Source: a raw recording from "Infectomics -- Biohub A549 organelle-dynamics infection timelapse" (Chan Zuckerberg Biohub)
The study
Live A549 human lung adenocarcinoma cells carrying fluorescent reporters were filmed on Mantis, a combined label-free and light-sheet microscope, to follow organelles over time with and without flavivirus infection. With this marker, 9 uninfected fields (well A2) and 45 fields given Zika virus at MOI 5 (five other wells) were filmed.

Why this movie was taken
It is one uninfected control field, with no virus or vehicle added; nobody chose it for what it shows. Left: fluorescence, green = SEC61B (endoplasmic reticulum), magenta = pAL17 (viral infection reporter). From general knowledge, not the record, such sensors are anchored in the endoplasmic reticulum and move into the nucleus once the viral protease cuts them. Right: label-free phase of the same field, one plane. 0.260 µm per pixel; 57 frames, 30 min apart, from 5 h to 33 h after the other wells were infected. The caption's note on empty frames, shown black, reads '9', probably frame number 9. Fluorescence is a projection that may not span the cells' whole depth, shown at gamma 0.7 and fixed contrast; bright parts can saturate. Bleaching, drift and focus are uncorrected. Fields of one well may overlap.

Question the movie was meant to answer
Without virus, how do the cells, the endoplasmic reticulum marker and the reporter's brightness and location behave over these 28 h, as a baseline for the infected wells?

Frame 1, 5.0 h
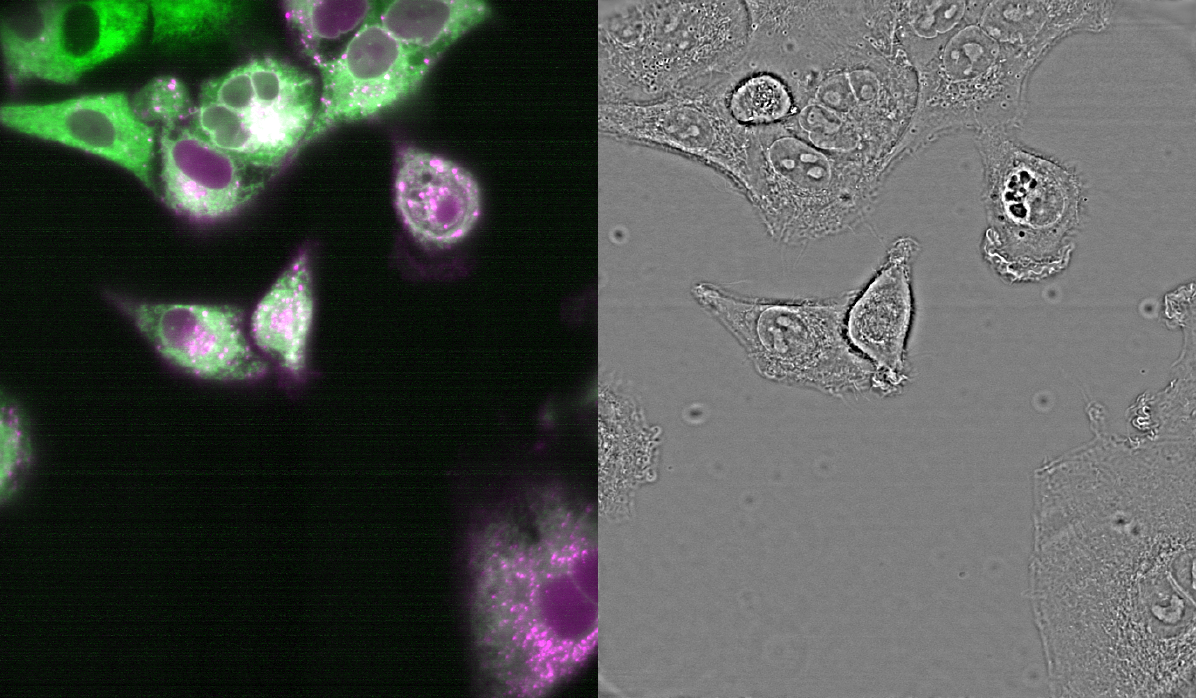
These A549 lung carcinoma cells are uninfected and show what the endoplasmic reticulum (ER) and the reporter do without viral protease. SEC61B, a subunit of the channel that passes new proteins into the ER, marks a network continuous with the nuclear envelope, so it fills the cytoplasm, outlines nuclei and leaves their interiors dark. Flaviviruses remodel this membrane to replicate. Sensors of this kind are held there until the viral protease cuts them and releases a fragment to the nucleus (a similar sensor: PMC9640912).

The cells are attached and sparse: an island, a touching pair and a few separate cells with open substrate to spread into. Phase shows clear nucleoli in most, and one isolated cell has a ruffled edge, probably a motile lamellipodium, beside strongly contrasting vacuoles or granules. A rounded cell on the island could be entering mitosis, loosely attached or dying. One island cell has several nuclear profiles around a dense SEC61B- and pAL17-rich area, suggesting a multinucleate or lobed nucleus from an earlier failed division.

Expression of both markers varies widely. Some pAL17 lies inside nuclei, notably in the island and the large flat cell. These nuclei stand out mainly because SEC61B is absent there; their pAL17 is dimmer than, or at most about equal to, the cytoplasm around them. A small soluble or leaked pool would explain this, and the faint pAL17 in the SEC61B-poor ruffle fits one. Infection should therefore be judged by enrichment over the cytoplasm. The cytoplasmic puncta may be lysosomes or aggregates.

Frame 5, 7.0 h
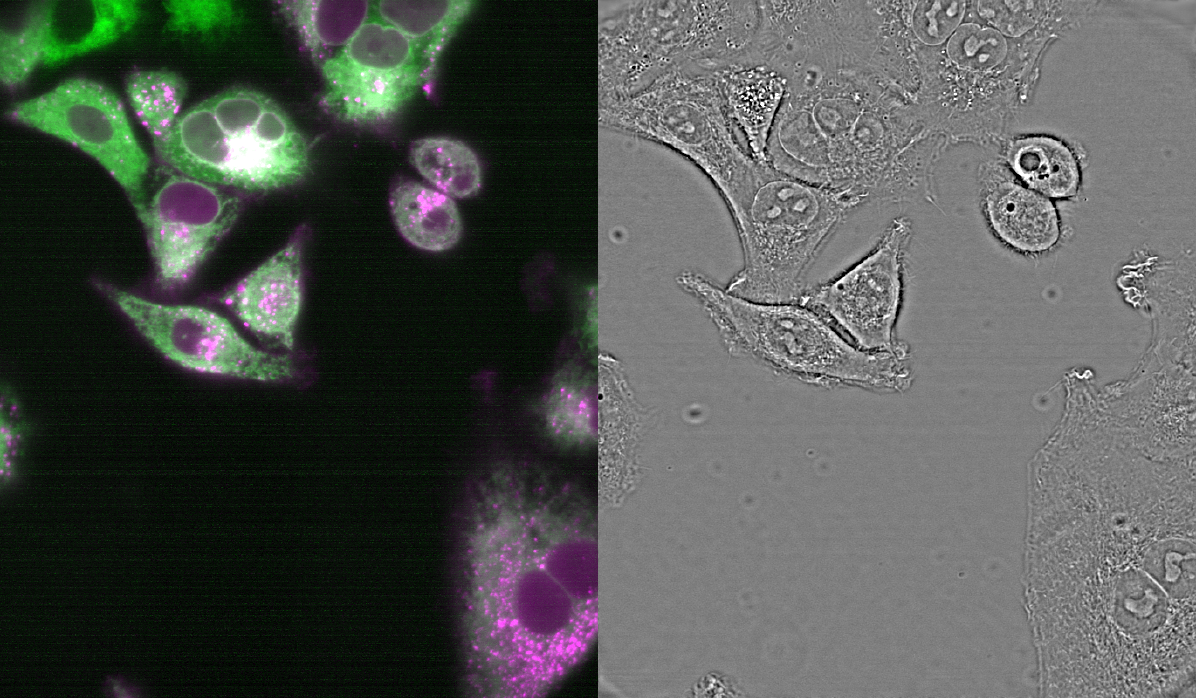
The isolated vacuolated cell has divided, so this uninfected culture is cycling. It was still spread at 6.0 h, a smooth sphere with no distinct nucleus at 6.5 h, and two daughters pressed together at 7.0 h. Rounding through division thus took about an hour or less. With the nuclear envelope open, the nuclear pAL17 pool probably mixed with the cytoplasm; the daughters' nuclei already show some again, consistent with re-import without viral protease. Inheritance is uneven: most vacuoles went to one daughter, while the other has more pAL17 puncta, clustered near the division plane.

The earlier rounded island cell did not divide or die: it flattened and is now wedge-shaped, suggesting it was loosely attached. Its pAL17-filled neighbour pushed out a ruffled lamella at 6.5 h and has reached the pair below. The multinucleate cell keeps its dense SEC61B/pAL17 region, and the large flat cell now clearly shows two adjoining nuclei, both holding pAL17.

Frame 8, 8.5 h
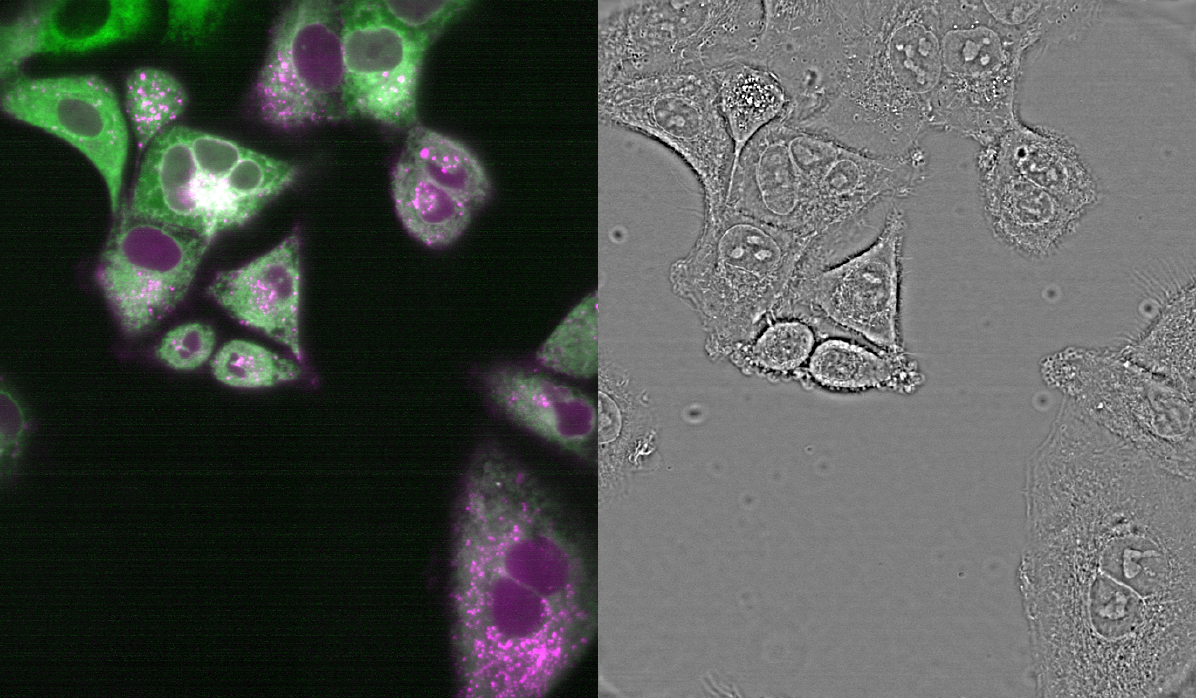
A second cell has divided, and it tests the earlier idea about nuclear pAL17. The lower cell of the touching pair was spread at 7.5 h, with pAL17 in its nucleus. By 8.0 h it was a sphere whose irregular central zone was dark in both markers, probably chromosomes and spindle excluding ER, with pAL17 puncta gathered around it. By 8.5 h two daughters had formed, with blebbing outer edges and weak pAL17 already back in their small nuclei. The nuclear pool therefore disperses at mitosis and returns within about 30 min without viral protease, which strengthens the re-import reading, although binding to chromatin after the envelope closes is also possible.

The first division's daughters have flattened side by side, and their nuclei have become distinct again, holding pAL17, so they took about 1–1.5 h to respread. The multinucleate cell keeps its separate nuclear profiles and has not entered mitosis. At the right-hand cell group, an elongated cell with a pAL17-positive nucleus has migrated into open substrate, led by a ruffled edge.

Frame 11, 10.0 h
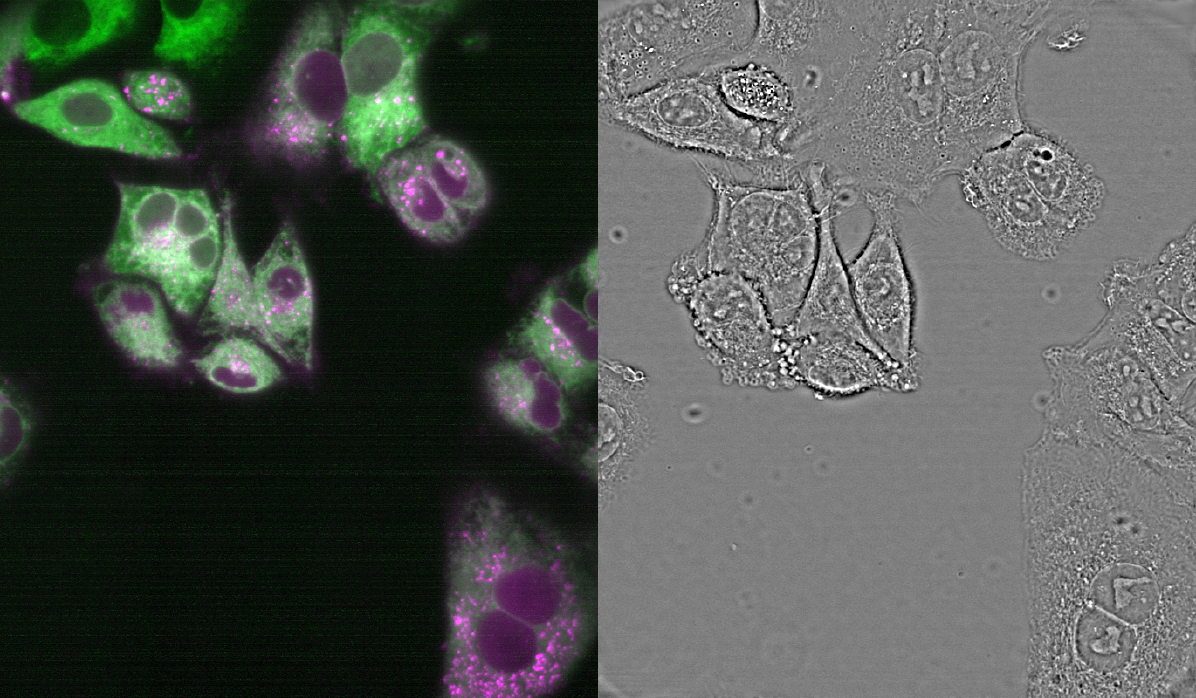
The island is reorganising as its cells pull on and release one another. The SEC61B-rich elongated cell and its granular neighbour separated from the rest; a thin strand, probably a retraction fibre, still spanned the gap at 9.5 h and was gone by 10.0 h. The multinucleate cell moved the other way, and its dense SEC61B/pAL17 region spread and dimmed, so that region looks more like crowded, thick cytoplasm than a fixed aggregate.

The second division's daughters took different paths. One apparently moved up between its neighbours and stretched into a wedge with a long process. The other stayed compact, and its curved nucleus now holds clearer pAL17, with puncta in the hollow, perhaps around the centrosome and Golgi. Nuclear refilling thus continues after mitosis without virus.

The cell whose nucleus was filled with pAL17 has contracted, with a beaded edge and a shrunken, irregular nuclear patch. It may be entering mitosis, or simply retracting and tilting its nucleus partly out of the projection.

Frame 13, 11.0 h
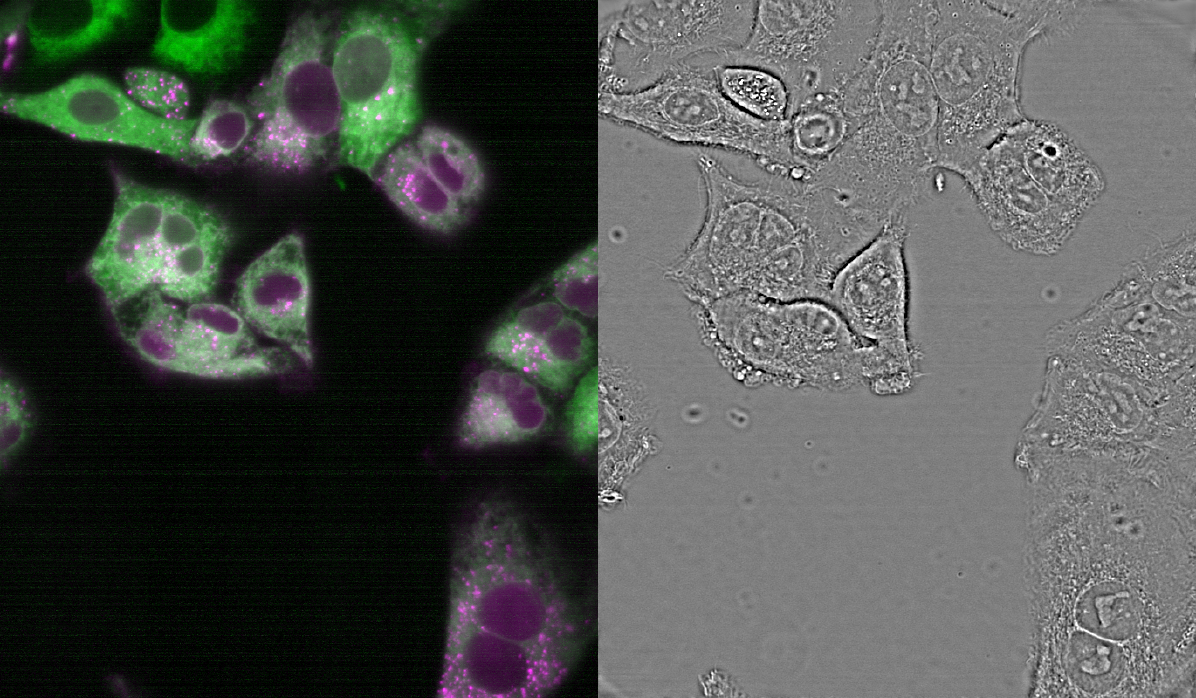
The stretched cell that the last note took to be a daughter of the second division has probably crossed from the island to the upper group. By 10.5 h it was a narrow column reaching the neighbours above. By 11.0 h the column was gone, and a small rounded cell with a pAL17-filled nucleus sat beside those neighbours. The likely mechanism is adhesion at the front, then rear release and contraction that pulled the body across, though the transfer itself fell between frames. Its compact shape need not mean mitosis, as its nucleus is intact.

The contracted pAL17-rich cell was not entering mitosis: its nucleus was large and smooth again at 10.5 h. By 11.0 h it and the compact daughter share an outline with two nuclei and no clear border; overlap is likelier than fusion, which this projection cannot exclude. The daughter's nuclear pAL17 almost vanished at 10.5 h under puncta, then returned, so nuclear position can mimic a change in reporter location in uninfected cells.

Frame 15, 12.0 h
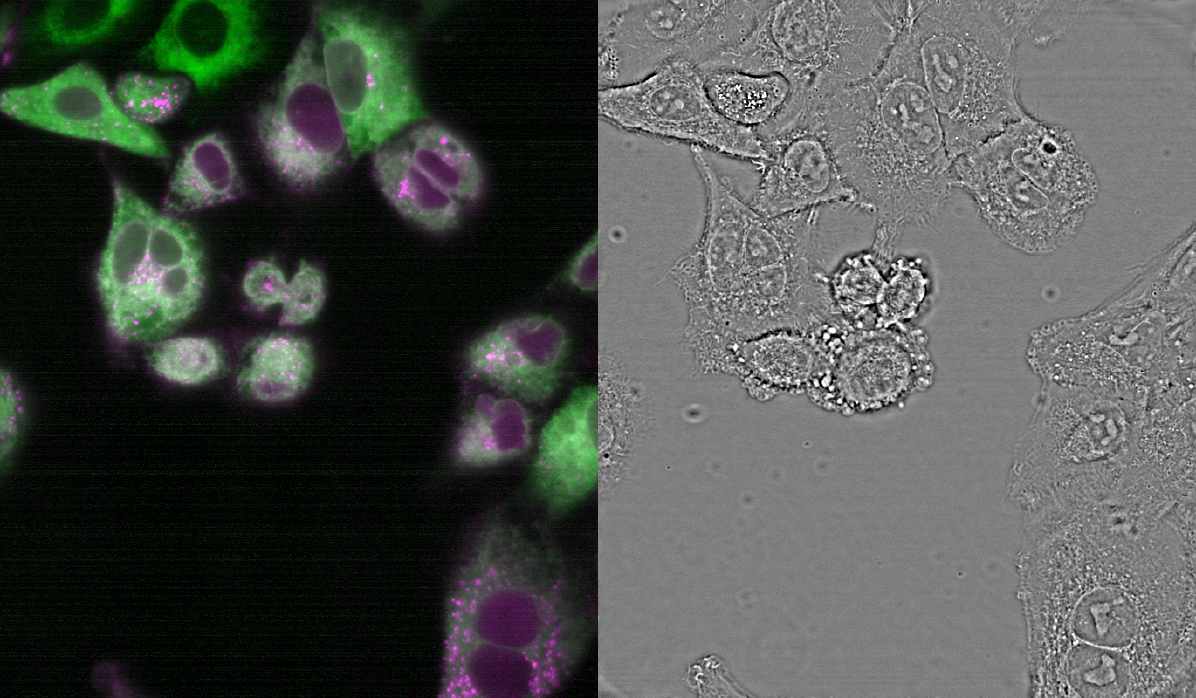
The wedge-shaped island cell has probably divided, the third division so far. At 11.5 h it had pulled in its corners, and a small pAL17-positive nuclear area remained beside puncta. By 12.0 h it was two rounded, blebbing lobes joined by a narrow bridge, with little nuclear pAL17. That fits late cytokinesis before re-import, but the step is fast and metaphase was not caught. An apoptotic cell breaking up could look similar; respreading with refilled nuclei would settle it.

The two cells sharing an outline have separated, so they were overlapping rather than fused. Both then rounded with beaded edges. One nearly lost its nuclear pAL17 contrast; the other keeps a faint patch near its edge. Mitotic entry is possible, but three neighbours rounding together could also reflect lost adhesion or local stress.

The small cell that joined the upper group has respread with its pAL17-filled nucleus intact, confirming that its compact shape was not mitosis.

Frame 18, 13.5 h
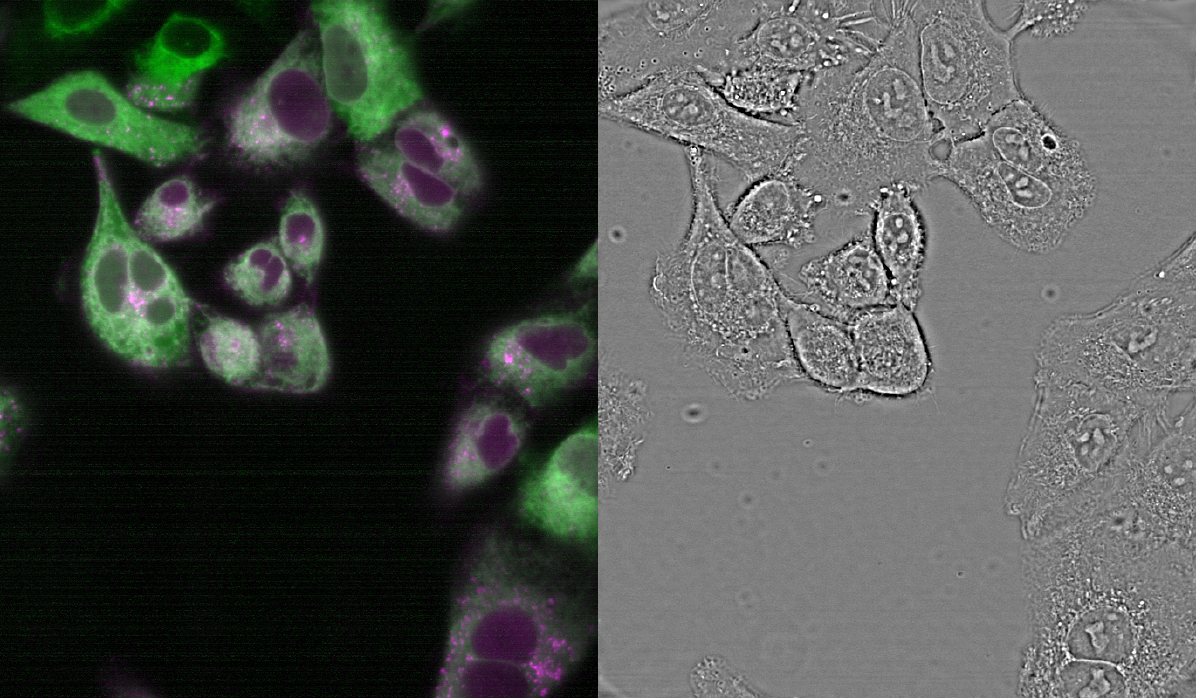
The third division is confirmed: the two lobes were daughters in late cytokinesis, not an apoptotic cell breaking up. Each had a pAL17-positive nucleus by 12.5 h, and these nuclei stood out more by 13.0 h as the cells began to respread, the third uninfected example of rapid nuclear return. One daughter's nucleus is split by SEC61B-lined clefts, probably infoldings of a newly rebuilt envelope, though a lobed or two-part nucleus is possible.

The larger of the two lower neighbours is probably entering mitosis. It had flattened around a smooth, pAL17-positive nucleus at 13.0 h. By 13.5 h it had rounded up, phase showed no nuclear outline or nucleoli, and a ragged SEC61B-poor zone had replaced the nucleus, as expected if the envelope had opened. Nuclear tilt is a weaker alternative. The smaller neighbour also hid its nucleus as it contracted, without such a zone.

A strongly SEC61B-positive cell in the upper group probably divided at the field edge. At 12.5 h it was a sphere on thick retraction fibres with an ER-free centre, at 13.0 h it was blebbing around a small re-formed nucleus, and by 13.5 h it had respread. Its sister is not in view.

The multinucleate cell drew out a long tail and kept its nuclei.

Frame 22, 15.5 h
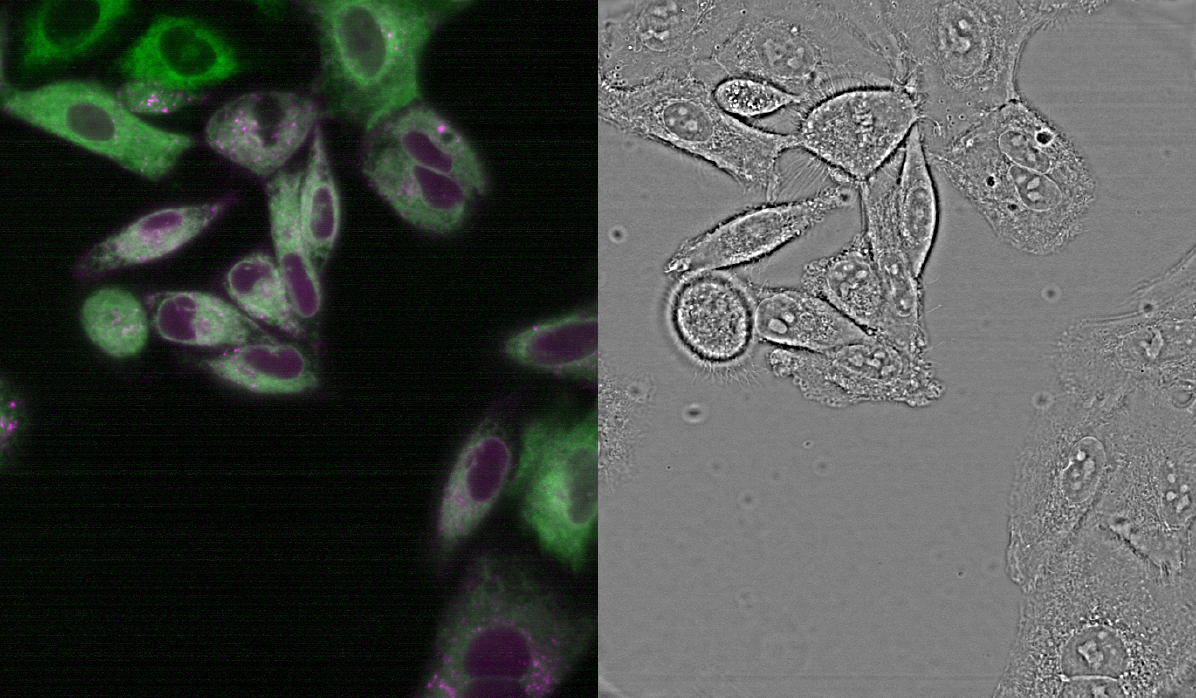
The larger of the two lower neighbours has divided, the fourth clear division, so its loss of nuclear pAL17 at 13.5 h was mitotic entry. It became two small spheres at 14.0 h, whose daughters had small pAL17-positive nuclei by 14.5 h and larger, clearly outlined ones by 15.0 h. One then stretched into a column while the other flattened. The smaller neighbour only spread, its nucleus intact.

Two more cells are probably entering mitosis. The multinucleate cell kept separate nuclei until 15.0 h, then withdrew its tail and became a sphere with no nuclear outlines, ringed by retraction fibres. If it divides, extra centrosomes could make its spindle multipolar; detachment or death is not excluded. The upper cell with the large pAL17-positive nucleus has contracted around an irregular zone dark in both markers, resembling chromosomes in the earlier mitosis.

The third division's split nucleus now looks like one notched body, favouring an infolded envelope.

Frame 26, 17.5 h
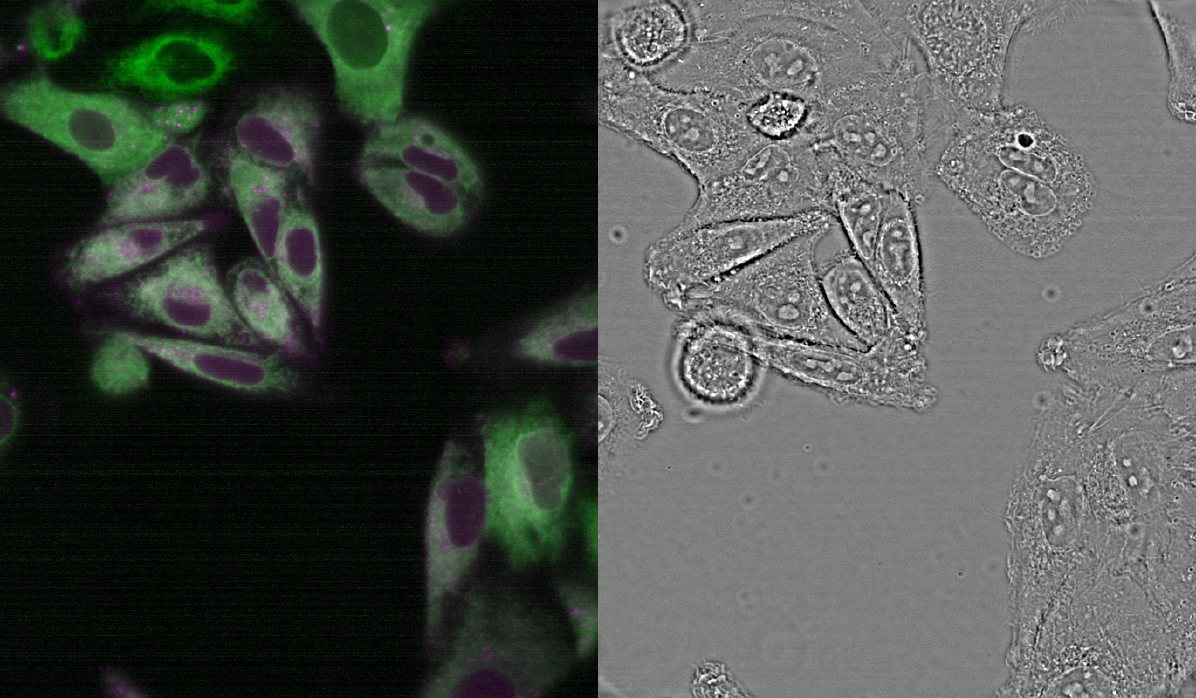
The upper cell with the dark central zone has completed the fifth clear division. By 16.0 h it was two daughters with small, lobed nuclear areas dark in both markers, and by 16.5 h pAL17 had returned to those nuclei, again without virus. One daughter's nucleus stays lobed to 17.5 h. The other first showed a large and a small compartment, then a single outline from 17.0 h, so they were probably lobes of one nucleus, although a micronucleus hidden behind it is possible.

The rounded multinucleate cell has not divided after at least 2 h, whereas the clearest earlier divisions took about an hour or less, and A549 mitosis elsewhere averages about 30 min (PMC3180452). If it is mitotic, the spindle checkpoint may be holding it because extra centrosomes misattach chromosomes. No chromosome-shaped gap in the SEC61B signal is visible, so detachment or early death remains open.

A SEC61B-rich cell at the edge of the upper group has probably entered mitosis. Curved SEC61B-marked membranes crossed its nuclear area at 17.0 h, and by 17.5 h it was a sphere around a dark central gap with no nuclear rim. Island cells meanwhile spread and lengthened, narrowing their gaps.

